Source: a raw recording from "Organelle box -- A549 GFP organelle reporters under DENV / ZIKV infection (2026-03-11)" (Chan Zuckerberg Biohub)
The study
Live A549 human lung adenocarcinoma cells, each well carrying one GFP-tagged organelle marker, were imaged in 3D on a spinning-disk confocal in two uninfected wells, a Dengue virus well and a Zika virus well. For this marker there are 9 Dengue, 9 Zika and 18 uninfected fields.

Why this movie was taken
It is one field of the Zika virus well (D1), part of a systematic collection and not chosen for what it shows. Left panel: GFP-tagged MAP1LC3B, a marker for autophagosomes, as a maximum projection that may not span the whole cell depth (gamma 0.7; the brightest parts can saturate). Right panel: label-free phase of the same field, one plane. Scale 0.353 µm per pixel. There are only 4 frames, at 0, 6, 12 and 18 h after the first; filming began a few hours after virus was added, exact time and dose not given. No channel reports which cells are infected. Cells can move, divide or detach unseen between frames. Bleaching, drift and focus are uncorrected. Fields of one well may overlap and are not independent replicates.

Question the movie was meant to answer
Do the GFP-MAP1LC3B signal, its distribution, and the shape or number of cells change over 18 h in a Zika virus well, or stay the same, and how does this compare with the uninfected and Dengue wells?

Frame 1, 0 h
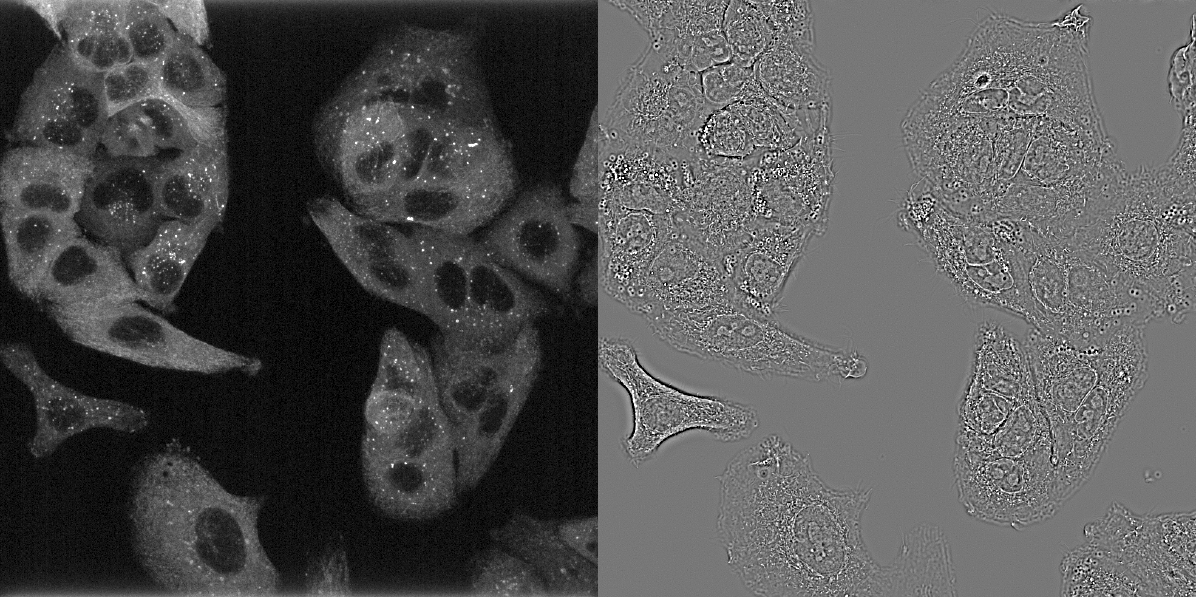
These A549 cells, an epithelial line from a lung tumour, are running what looks like ordinary low-level autophagy. MAP1LC3B sits mostly free in the cytosol until the conjugation machinery attaches it to phosphatidylethanolamine on a forming autophagosome. There it helps to capture cargo, and after fusion with a lysosome the inner pool is degraded. Puncta therefore report a balance between formation and clearance, not flux. In other work, Zika virus remodels the ER into replication sites, and its NS4A and NS4B proteins can induce autophagy, while its protease cleaves the ER-phagy receptor FAM134B. The experiment asks whether that conflict shifts this balance or damages the cells.

Now, most cells hold a diffuse cytosolic MAP1LC3B pool around darker nuclei, plus a few to several dozen puncta, often gathered near the nucleus where lysosomes commonly concentrate. A few larger bright bodies may be clustered autophagosomes, autolysosomes or tag aggregates. Cells differ in both diffuse level and puncta, which could reflect expression, thickness or metabolic state as easily as infection. The cells remain spread and attached in islands, with a few more isolated; some in the left island are packed with granules or vesicles in phase. Hours after virus addition, no widespread rounding or detachment is visible, but infection status is unknown and this is not a pre-infection baseline.

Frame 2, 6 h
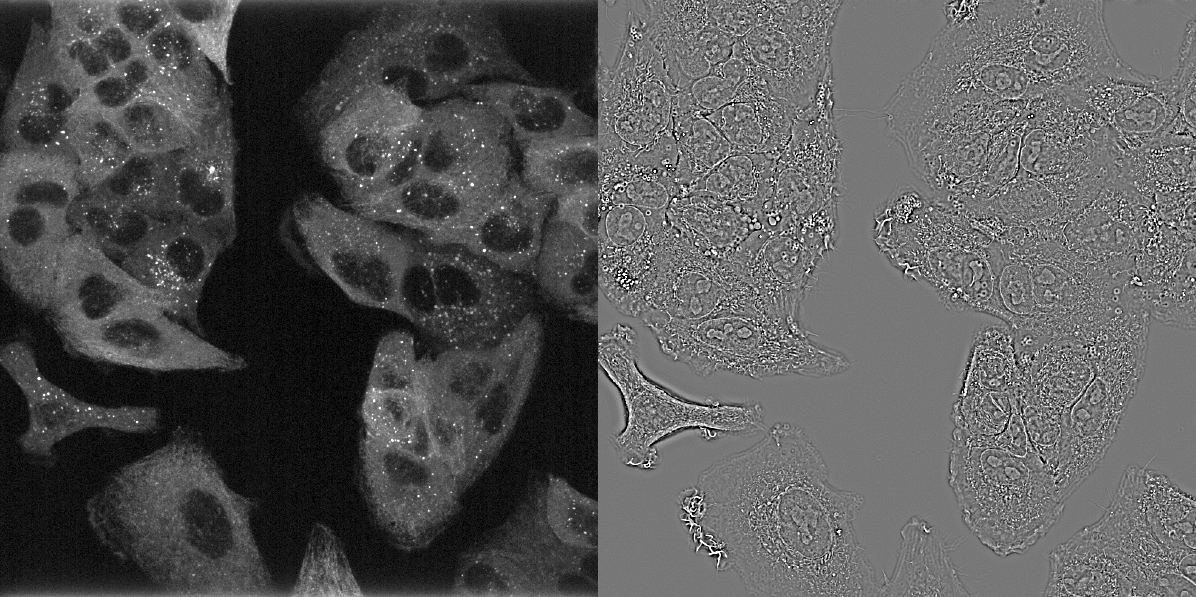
The cells still carry autophagosomes at much the same density as before, about 18 to 19 puncta per 1000 µm², while moving and closing gaps, with no sign of widespread virus-induced damage. Puncta alone do not show how fast they are made or cleared. The clearest MAP1LC3B change is in the cell with two adjacent nuclei in the right island. It now holds roughly 1.7 times as many puncta, mostly beside the nuclei, while its diffuse signal has fallen by about a third and that of the cells below it has not. More MAP1LC3B may have been conjugated onto membranes, or lysosomal clearance may have slowed; the cell also covers more area, so thinning could explain the weaker diffuse pool. The isolated three-armed cell below the left island has gained bright puncta too, but most neighbours do not follow, so this is not a field-wide shift and cannot be assigned to Zika.

Several large bright bodies in the upper right island are no longer where they were, and a compact one about 3 µm across now sits beside a nucleus at the left island's outer edge. Turnover, movement or clustering could explain this, so large bodies need not all be one structure.

More cells now fill the right side of the right island, probably by migration, some perhaps from beyond the field edge, though unseen division could contribute. The left island's coarse granules have shifted between places rather than simply faded, and cells remain spread and attached.

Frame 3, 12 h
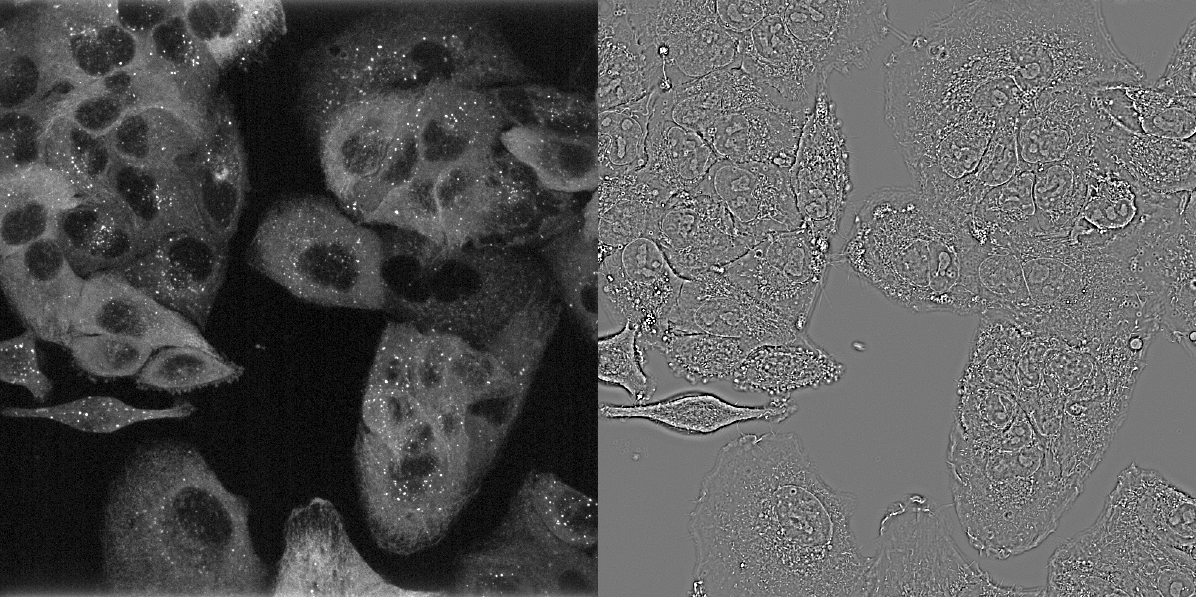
The cells still cover more ground, and MAP1LC3B puncta rise and fall cell by cell while their overall density holds at about 19 per 1000 µm². The paired-nuclei cell in the right island has lost most of its puncta and its diffuse MAP1LC3B has dimmed again, to under half its starting level, while the cells below it stay bright. Clearance by lysosomes, loss of the protein or thinning could each explain this, and a focus change could also hide puncta. In the left island, one cell's dense perinuclear cluster has dispersed and dimmed while puncta gather between two nuclei next door. Neighbours are therefore out of step, though the balance of formation and clearance behind it cannot be read from puncta alone.

At that island's lower tip, two small cells with similar diffuse MAP1LC3B and few puncta now sit where one long-tailed cell lay. They are probably daughters of an unseen division; their fringed edges fit respreading or retraction. Below them, the isolated three-armed cell has given way to two thick, punctate cells, one a narrow spindle and one at the field edge. They too may be daughters, although one could have crawled in.

The large body at the left island's outer edge persists beside a nucleus, now curved and about 5 µm long rather than 3, which fits a growing or merging cluster or an aggregate. Its cell has drawn in to a narrow, thick-edged shape, so it is losing spread area. Widespread detachment is still absent, and no change can be tied to Zika.

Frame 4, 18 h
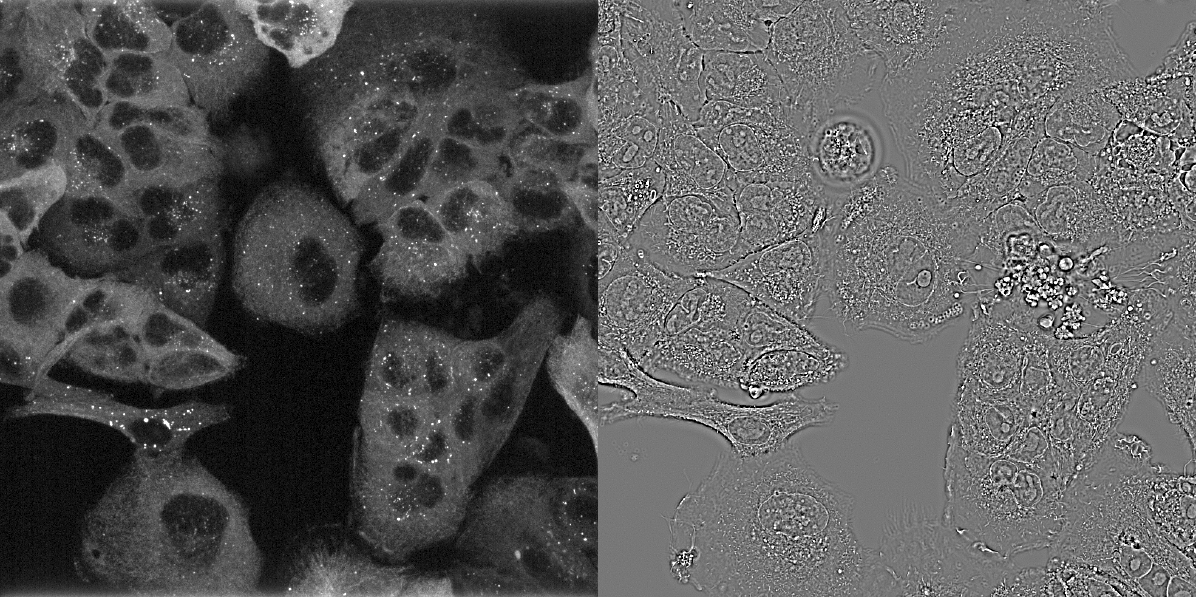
The paired-nuclei cell in the right island has probably died. Its territory now holds almost no MAP1LC3B above background, and phase shows a heap of blebs and vesicles there, with retraction fibres along the gap. Apoptosis with later membrane rupture could explain why the fragments hold so little MAP1LC3B, though fragments above the projection would also look dark. The diffuse pool had been falling since 6 h, so decline may have begun well before the cell broke up. Upper neighbours stay spread with ruffled fringes facing the gap, and the cell beside it now stands apart.

At the left island's outer edge, a round, granular cell about 19 µm across with faint, blurred MAP1LC3B has lifted up, probably the one that carried the large body and had already narrowed. Detachment before death fits this history and the coarse granules; mitotic rounding is not excluded, since the chromosomes are not resolved.

The spindle cell below that island has probably spread; large bright bodies now crowd its nucleus, the biggest covering about 4 µm² against roughly 1 µm² at 12 h, while most cells keep scattered puncta. One likely death without an infection marker cannot be assigned to Zika. In A549 cells given an epidemic Zika strain, apoptosis was undetectable at 24 h and appeared at 48 h (PMC6912272), so a virus-driven death this early would be unusual but possible.

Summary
These A549 cells keep MAP1LC3B in two pools: a diffuse one that is mostly free protein, and puncta that probably include lipid-conjugated protein on autophagosomes. Formation, fusion with lysosomes and degradation together set puncta abundance, and snapshots 6 h apart cannot measure that flux.

At 0 h, neighbours already differed in both pools. At 6 h, the paired-nuclei cell in the right island held about 1.7 times as many puncta while its diffuse pool fell by a third. By 12 h it had lost most puncta and dimmed further, while clusters dispersed in one left-island cell and gathered next door. Small cells at that island's lower tip suggested an unseen division, and the three-armed cell below had given way to two. At 18 h, blebs and vesicles occupied the paired-nuclei cell's site, so it probably died. A left-island edge cell, already narrowed at 12 h, had probably lifted and rounded, and large MAP1LC3B bodies crowded the spindle cell's nucleus. Most cells stayed attached with scattered puncta.

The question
This field answers the question partly. MAP1LC3B changes in individual cells, but field-wide it stays nearly the same: about 18 puncta per 1000 µm² at 0 h and 17 at 18 h, with a steady median diffuse signal. Cells spread from about 49% to 69% of the field, with probable divisions by 12 h and one probable death by 18 h. Entry and exit at the field edges prevent a reliable growth count.

Against other wells, five other fields show no Zika-specific shift. Puncta held near 18 per 1000 µm² in one uninfected well, fell in two fields of the other uninfected well (16 to 9 and 20 to 13, where phase detail also weakened, so focus may contribute), and held near 18 in the Dengue field and 23 in another Zika field. Cell cover rose in all five. The controls differ from each other as much as from the infected fields. I saw no comparable debris heap in the other five, but one death in six fields sets no rate. Infection is unmarked and no pre-infection frame exists, so whether Zika matters remains open. Effects after 18 h are not excluded; in A549 cells given an epidemic Zika strain, apoptosis appeared only at 48 h (PMC6912272).

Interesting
1. The paired-nuclei cell's diffuse MAP1LC3B fell steadily, to about two thirds at 6 h and 40% at 12 h, before its probable death. Early decline, MAP1LC3B consumption or thinning as its area grew could explain this. Confidence is moderate for death and low for the link. Film every few minutes with a volume dye, a caspase reporter, a membrane-rupture dye and viral antigen staining afterwards.

2. Large bodies crowd the spindle cell's nucleus as it spreads at 18 h, the biggest about 4 µm² against 1 µm² at 12 h. They could be clustered autophagosomes, autolysosomes or tag aggregates. I am fairly confident of the change, but not of its cause. Test with LAMP1 and p62, a lipidation-deficient MAP1LC3B mutant and bafilomycin, which blocks lysosomal degradation.

3. A cell at the lower field edge shows streaked MAP1LC3B running toward its free margin from 0 to 12 h. This could be microtubule association, known for this protein family, or cytoplasm shaped by ridges or stress fibres, since phase also looks striated. Confidence is low. Image tubulin, actin and free GFP, then add nocodazole.

